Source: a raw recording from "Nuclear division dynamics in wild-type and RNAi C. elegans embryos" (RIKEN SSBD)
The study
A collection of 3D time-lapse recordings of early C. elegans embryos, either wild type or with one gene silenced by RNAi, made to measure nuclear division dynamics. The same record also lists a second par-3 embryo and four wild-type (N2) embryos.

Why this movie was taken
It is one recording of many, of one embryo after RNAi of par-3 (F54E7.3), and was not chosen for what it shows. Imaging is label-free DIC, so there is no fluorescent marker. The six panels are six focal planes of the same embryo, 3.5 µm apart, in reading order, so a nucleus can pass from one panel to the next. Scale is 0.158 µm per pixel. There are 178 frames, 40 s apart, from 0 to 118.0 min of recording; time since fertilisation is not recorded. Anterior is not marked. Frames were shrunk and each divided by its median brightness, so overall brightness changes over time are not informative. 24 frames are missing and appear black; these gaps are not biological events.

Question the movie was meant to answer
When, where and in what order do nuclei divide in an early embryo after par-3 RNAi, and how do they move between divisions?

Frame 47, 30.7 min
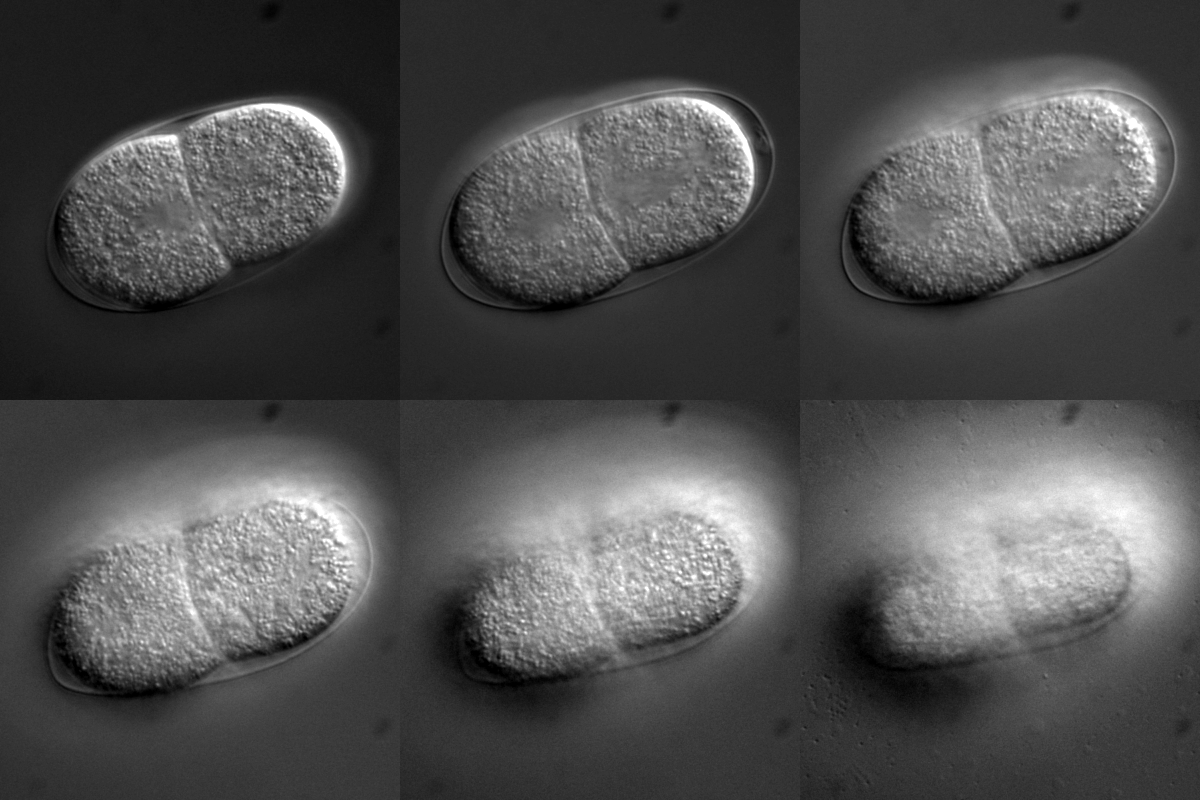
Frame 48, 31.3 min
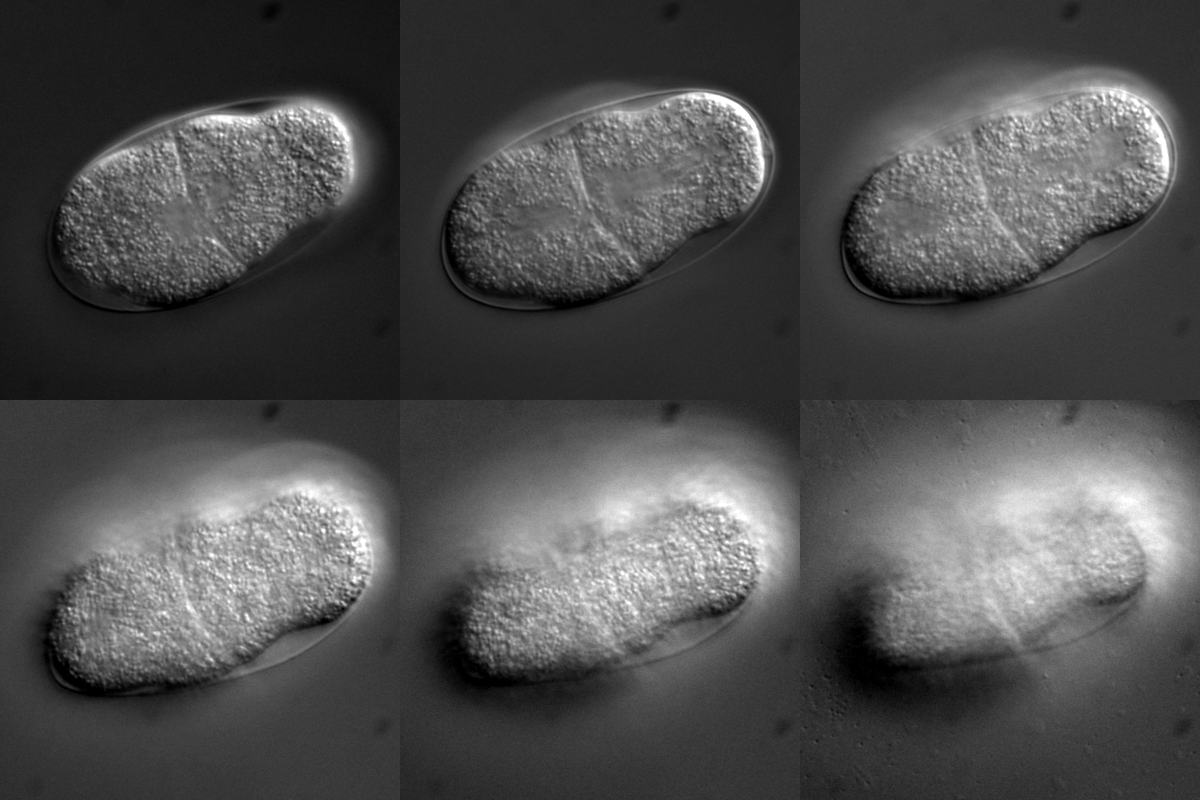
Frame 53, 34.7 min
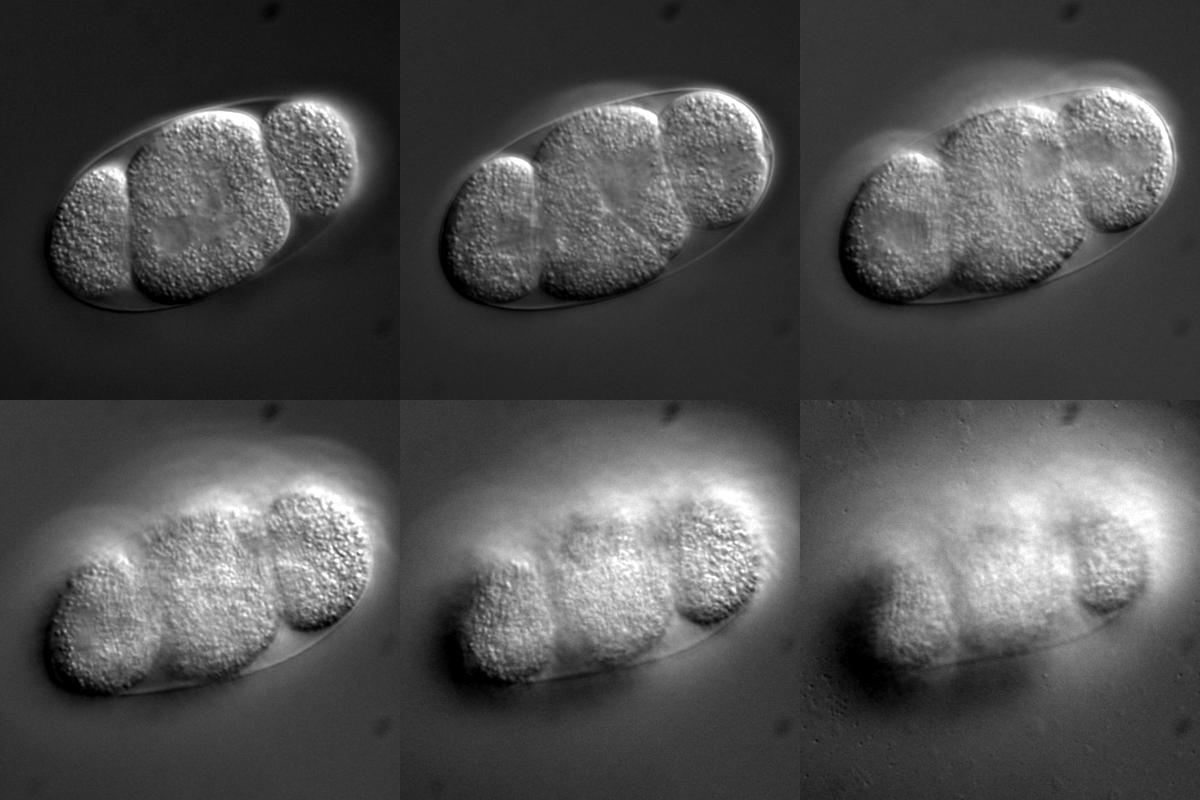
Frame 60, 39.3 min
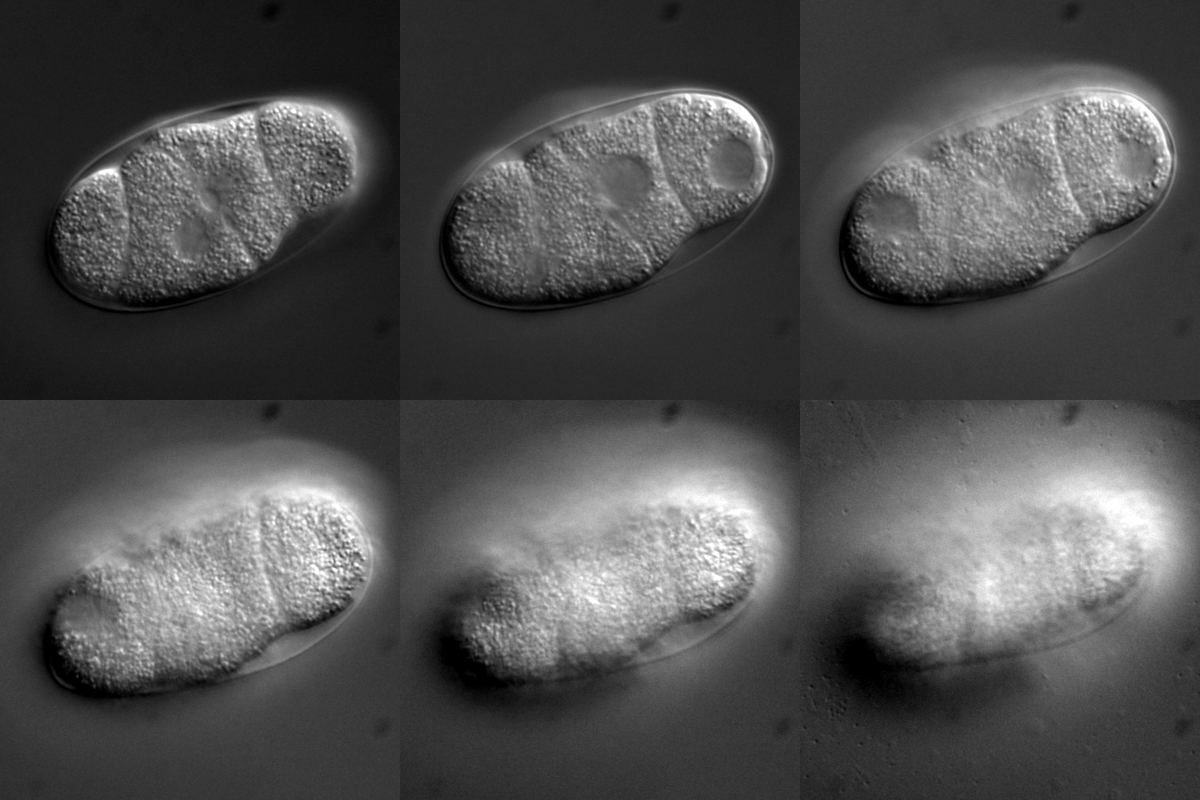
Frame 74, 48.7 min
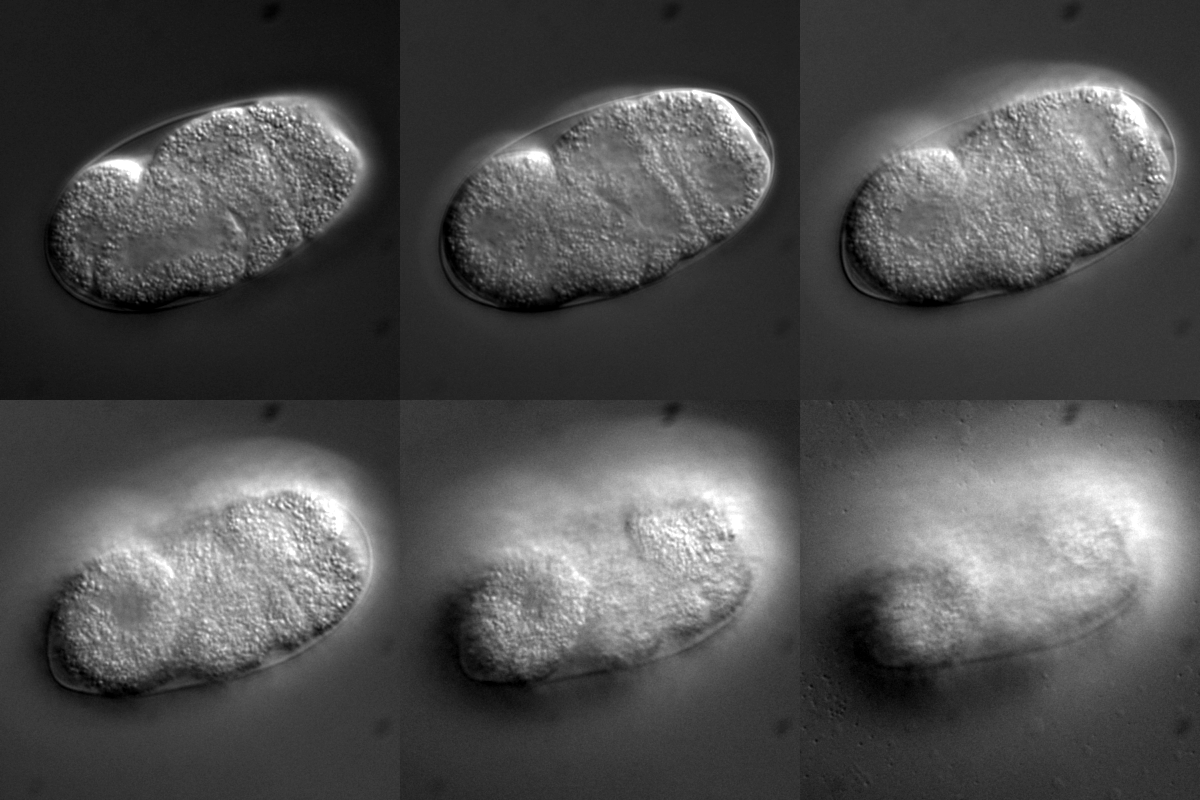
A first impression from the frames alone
The posterior mitotic lag grows each round, as expected if the posterior line simply runs a few per cent slower from the two-cell stage on. Envelope-breakdown times in the notes give a posterior lag of about 40 s, then 1 min, 2-3 min and 5 min. For the leading cells, successive breakdowns are roughly 17, 19 and 23 min apart. For the posterior-end line they are roughly 18, 21 and 25 min apart. The ratio therefore stays within several per cent while the absolute lag accumulates. This differs from two readings in the notes: a synchronous embryo, or asymmetry that appears late. It suggests a small heritable difference already set at the two-cell stage, despite equal cleavage. Residual PAR activity, a PAR-3-independent cue or a small volume difference could set it. The first two lags rest on one or two 40-s frames, and the leading cell is not proven to be the same lineage in every round.

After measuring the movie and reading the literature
Back-end cells lag slightly without PAR-3
In two worm embryos treated to remove the polarity protein PAR-3, all eight rear-half cells entered division about two to three minutes after the front-half cells at the eight-cell stage, but the delay did not grow steadily by a fixed percentage as had been proposed.

The proposed mechanism, a rear line that runs a fixed few per cent slower from the two-cell stage, failed the test that could be run. When I rescored the nuclei with labels hidden, the rear lag in this embryo was the same at four and eight cells (2.33 and 2.25 min) and the cycle-length ratio between those stages was 1.00. The decisive tests, lineage-marked timing at about 10-s intervals and a par-3 null, cannot be run here.

What does hold is simpler. In a normal worm embryo the rear cell divides about two minutes after the front cell, and rear lineages fall further behind. After par-3 RNAi a weak version remains. At eight cells, 8 of 8 P1-side nuclei in 2 of 2 embryos lose their envelopes after all 8 front-side nuclei, by 2.3 and 2.6 min on average. At four cells it is 3 of 4 P1-side nuclei. At two cells the lag is about 0.3 min and zero is not excluded in either embryo. The same labelled scoring finds 1.7 and 6.7 min in wild type, so it detects a known lag and the par-3 lag is smaller. Two embryos are the independent sample, and ancestry is assigned by position.

Labelled scoring gave ratios of 1.10 then 1.05 here and 1.02 then 1.15 in the second par-3 embryo; label-hidden scoring of the second interval gave 1.00 and 1.08. The embryos do not share one profile. A delay set once and carried fits the main embryo better than a compounding one.

At sixteen cells the reader's 5 min describes the leftmost nucleus (f140-142), but another rear-half nucleus is lost only around f145-146, and the leftmost cell seems to come from the EMS-position cell. The "posterior-end line" is therefore probably not one lineage.

Could the data handling make this? Black frames, 40-s sampling and planes 3.5 µm apart can shift single nuclei by one to two frames, and one main-embryo nucleus fades three frames earlier in one plane than in the next. That can create or erase the two-cell lag and any difference between ratios. It is unlikely to put all eight rear nuclei last. Median-brightness scaling does not alter outlines within a frame.

The cause is untested: incomplete RNAi, a PAR-3-independent difference and a small size difference all remain. The nearest opened paper, PMC7972452, equalised the first cleavage by another route and found residual asynchrony and effects in P1 descendants. The record has no timings, I found no source paper, and two relevant papers were unreadable.

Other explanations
1. Incomplete RNAi leaving some PAR polarity (about 45% as cause). For: a weakened version of the wild-type order. Against: cleavage is near equal and there is no P2-specific delay in the main embryo. Needs a null; not testable here.
2. A PAR-3-independent rear difference (about 25%). Untestable in DIC.
3. Small size difference (about 15%). Two-cell cross-section shares: AB 51-53% (main), P1 45-51% (second), against AB 62-64% in one wild type. The mask includes eggshell space and the line is hand-drawn. With volume powers up to about 0.4 (PMC4309120), a few per cent in size gives roughly 1-3% in cycle length.
4. A one-time delay that is then carried, not compounded. In the main embryo the mean lag is flat from four to eight cells (2.33, 2.25 min), which fits this better than compounding.
5. Delay appearing mainly at eight cells. Labelled scoring of the second embryo favours it (increments 0.3, then 2.7 min); label-hidden scoring weakens it (mean lag already 1.2 min at four cells, then 2.6).
6. Choice of cell: comparing the earliest nucleus with a position-chosen rear nucleus inflates the lag as cell number grows. At sixteen cells the leftmost nucleus appears where the EMS-position cell divided, not in the P2 line (inferred).

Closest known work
Nearest: PMC7972452 (Jankele et al. 2021; opened in passages). Same: first cleavage equalised, AB-P1 asynchrony reduced, residual asynchrony kept even in inverted embryos, and cell-cycle effects carried through P1 descendants. Differs: lin-5 inactivation with polarity intact, H2B timing with lineaging; par-3 was not tested in the passages read. Left as new: only that a whole-P1-side delay is seen at eight cells in two par-3 RNAi embryos, and I cannot say this is absent from papers I could not read.

PMC7859328 (review; opened in passages): P1 about 2 min after AB, through the checkpoint, PLK-1 and cyclin B3. No par-3 lag by round in the passages read.

PMC4309120 (opened in passages): cycle length follows cell volume with lineage-specific powers; wild type, ptp-2 and ima-3.

PMC4501849 (opened): screen of division asynchrony; no match for par-2, par-3 or par-6 in the available text.

PMC7255879 (not opened; abstract): CYB-3 higher in AB than P1 and in EMS than P2.

PMC6891102 and PMC4033775 could not be read.

Near-synchrony after par-3 loss is established knowledge, not checked in a primary paper here.

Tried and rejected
Came out against the claim: label-hidden ratio 1.00 in the main embryo from four to eight cells, with the mean lag flat; labelled ratios moving in opposite directions in the two embryos; two-cell lag compatible with zero in both.
Went against my own reading: in the second embryo at four cells one P1-side nucleus (EMS position) was lost at the same time as ABa. In labelled strips the EMS-anterior nucleus of the main embryo fades early in z1 (about f98-99) but persists in z2 to about f101-102, so its score depends on plane. P2a of the main embryo is blurred.
Automatic granularity clock: rejected, because spindles and neighbouring smooth areas keep the score low.
Could not be run: lineage-marked timing at 10-s intervals, par-3 null, measured cell volumes. Two-cell nuclei were not rescored with labels hidden.
Sixteen-cell ratio not calculated, because lineage could not be held across planes; the second embryo is too rough there (AB loss about f132-134, some rear nuclei to about f138-140).
Not scored: wild-type eight-cell lag. Not opened: wt_N2_030304_02 and wt_N2_030204_03.

